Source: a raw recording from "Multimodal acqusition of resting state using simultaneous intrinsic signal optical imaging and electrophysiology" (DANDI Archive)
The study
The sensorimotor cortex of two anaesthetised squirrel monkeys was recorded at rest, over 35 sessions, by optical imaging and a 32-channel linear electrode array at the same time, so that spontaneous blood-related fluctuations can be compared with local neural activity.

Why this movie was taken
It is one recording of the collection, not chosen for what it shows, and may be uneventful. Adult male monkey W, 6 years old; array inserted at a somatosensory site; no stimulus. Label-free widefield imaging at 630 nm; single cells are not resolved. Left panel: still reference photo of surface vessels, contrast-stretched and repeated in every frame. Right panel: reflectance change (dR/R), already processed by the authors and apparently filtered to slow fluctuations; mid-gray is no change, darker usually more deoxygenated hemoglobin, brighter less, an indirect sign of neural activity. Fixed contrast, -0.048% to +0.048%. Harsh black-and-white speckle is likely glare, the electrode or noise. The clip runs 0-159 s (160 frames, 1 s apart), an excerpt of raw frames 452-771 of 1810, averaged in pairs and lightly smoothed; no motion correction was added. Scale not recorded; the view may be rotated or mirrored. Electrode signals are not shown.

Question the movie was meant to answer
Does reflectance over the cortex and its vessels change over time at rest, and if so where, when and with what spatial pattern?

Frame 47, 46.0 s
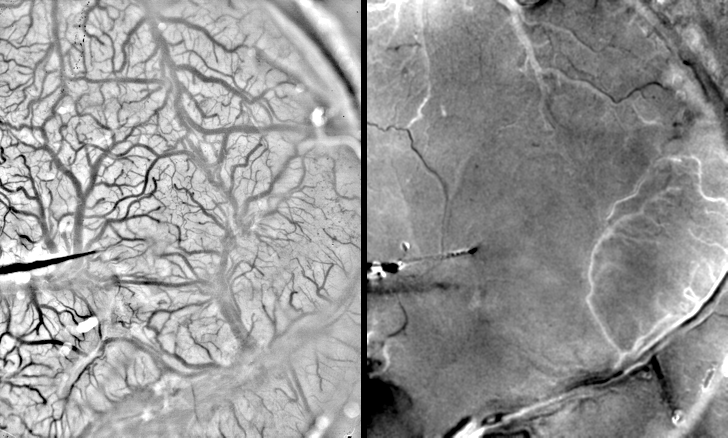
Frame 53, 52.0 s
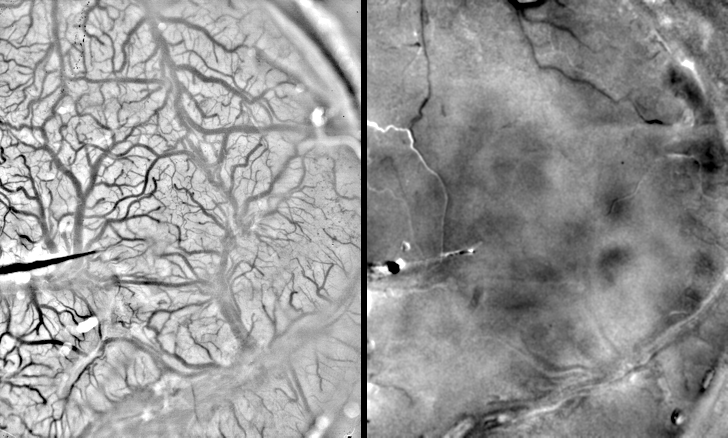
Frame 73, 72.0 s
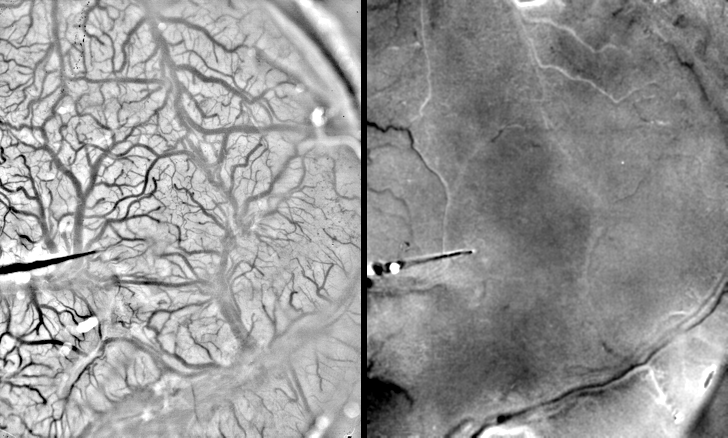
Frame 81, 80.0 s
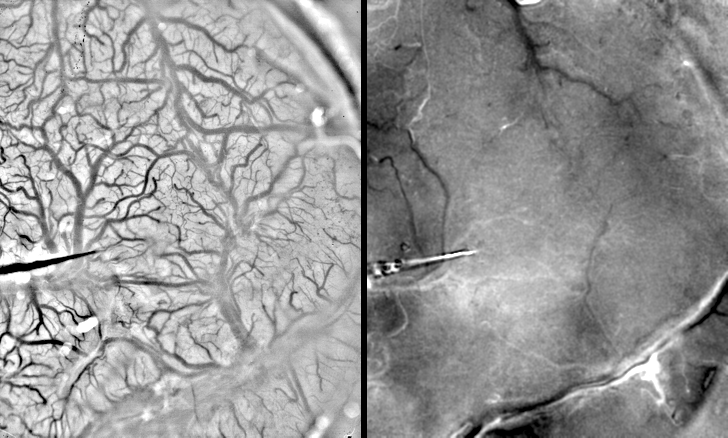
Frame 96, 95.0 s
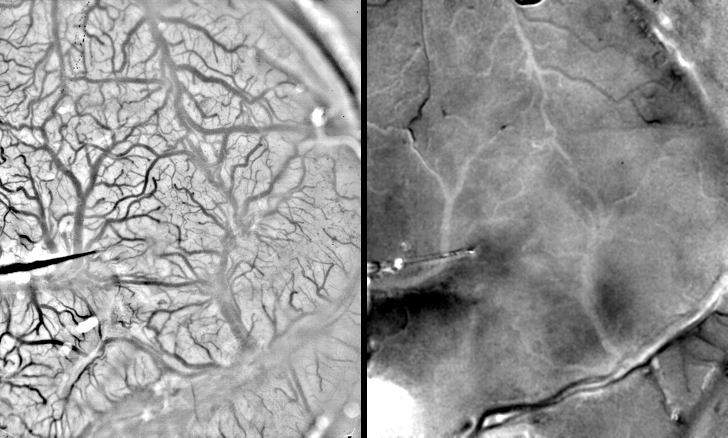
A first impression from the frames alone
A fixed point on the pial network repeatedly separates vessel segments in opposite states. Seen: at 45-46 s the top vessel is bright down to a sharp point and the branch toward the electrode is dark; at 52-54 s this is reversed; at 77 s it is bright above and dark below again; at 104 s a bright segment ends abruptly above a dark one; at 138-140 s the top is dark and the upper-left branch bright; at 152 s dark above and bright below. The switch stays at about the same place. Established knowledge: pial arteries can be joined by anastomoses, and vasomotion can be coordinated along a vessel. Inference: this may be a phase break between independently oscillating arterial segments, or two vessels that only overlap or touch. The notes report single reversals, but not the recurring fixed location as a possible vasomotor boundary.

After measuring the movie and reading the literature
Two blood signals run side by side
Where two small surface vessels of one monkey's brain join, their brightness often changes in opposite directions, and in three of three recordings that show the junction the two signals lie next to each other just past it, as would be expected if two streams of blood met and flowed on without mixing, although two separate touching vessels are not ruled out.

No test here shows flow direction, oxygenation or a single lumen; these need red-cell tracking, a second wavelength and angiography. What follows is one junction in one animal.

On the somatosensory cortex of monkey W, a vessel from the top of the view and a branch from the left meet and continue as one trunk toward the electrode. The first reader saw brightness switch sign here. Mostly this holds: the top vessel and the left half of the continuation correlate at -0.81 and are opposed in 92 of the 100 frames in which both are strong, in 14 runs. But one of the reader's six times, frame 153, has its switch lower, near y143, so the place is not strictly fixed.

The vasomotor phase break is not supported. Just below the junction there are two stripes side by side. The left follows the left branch (r=0.91), the right the top vessel (r=0.77), within a band that looks like one vessel. A phase break along an arterial wall would not place opposite signals across the width. Two inflows that run on without mixing would.

Motion fitted elsewhere predicts about a tenth of the split in this movie, and the split is about six times as two-sided as the median vessel point. Averaging and smoothing would blur such stripes, not make them; the authors' own processing is undescribed. The split appears in 3 of 3 recordings that show the junction, but motion explains 66% of one half in rec_16217873, where opposition nearly vanishes once it is removed, and rec_16217874 had no motion test. A second confluence shows the same side-order in 1 of 1 movie measured. Opposition of the inlets is seen in 1 of 2.

I infer veins draining different cortical patches. Several measurements speak against it. The top stripe ends after about 13 pixels in two recordings; the trunk beyond does not carry its signal, and the lower trunk's halves correlate at +0.70. The left half keeps a negative top-vessel term. Delays are below the sampling interval and inconsistent. A separate vessel that dives at that point remains a serious rival, so I put streams at about 60%.

Laminar oxygen patterns at confluences are already reported in rabbit retina, with the same explanation (PMC3172231). The record says nothing of it, and I did not find the authors' paper. At most this is a cortical, time-resolved case of a known phenomenon. If it is right, pixels on a vein just past a junction can carry signals of distinct territories, which matters for resting-state maps.

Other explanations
(1) Two adjacent or overlapping vessels, such as an artery beside a vein that dives at x47, y142 (about 25%). For: abrupt end of the stripe at the same place in 2 recordings, antiphase, no top signal downstream. Against: one band of similar tone in the reference, though the two panels are offset by about 1-2 px, so 'one vessel' is a visual judgement; same side-order at a second confluence. (2) Hydraulic competition as the main cause, inflow from one vessel displacing the other (about 6%). For: residual negative coupling in 2 of 2 movies regressed. Against: inlets not opposed in rec_16217873. (3) Vasomotor phase break between arterial segments, the first reader's idea (about 4%). Against: opposite signals coexist across the width, which a change along one wall would not give; no artery shown. (4) Motion, focus or processing artefact (about 5% for the main movie). Against: checks. For: strong in rec_16217873. Excerpting, two-frame averaging and 0.7-px smoothing blur rather than create opposite stripes; my background subtraction can add weak side lobes, but the stripes are visible in frames without it. The authors' own dR/R processing and temporal filter are not described and could set the amplitude and lengthen correlations.

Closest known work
PMC3172231 (nearest; passages opened): rabbit retina, hyperspectral oximetry. Reports oxygen gradients inside vessels, some with laminar patterns, often at confluences, attributed to vessels draining different tissues; dampened by ischaemia, arrest or hyperoxygenation. Same: within-vessel patterns at confluences. Differs: retina, snapshots, real oximetry; here cortex, one wavelength, time courses. Left as new: only that slow resting signals of two cortical vessels stay adjacent past one junction in one monkey. PMC6876656 (passages opened): aqueous runs as a separate laminar column in human episcleral veins. Same: unmixed streams in a vein. Differs: aqueous, not two blood streams. PMC7873496 (keyword lookup): no match. PMC5622169 (not opened; abstract): slow flow oscillations in rat pial microvessels; concerns the vasomotion idea, no confluences in the abstract.

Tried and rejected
Motion as the cause in the main movie (too small). Vasomotor boundary on one artery. Left-trunk delay as a flow velocity: too short, unstable, not reproduced in rec_16217874. First seeds gave weak correlations (main left-top r=-0.23; rec_16217873 top and left seeds) and were replaced by ridge-following traces, which are stronger partly because pixels were chosen on the vessel. General antiphase: not seen in rec_16217873. The boundary-position measure: partly circular. Two last searches were refused.

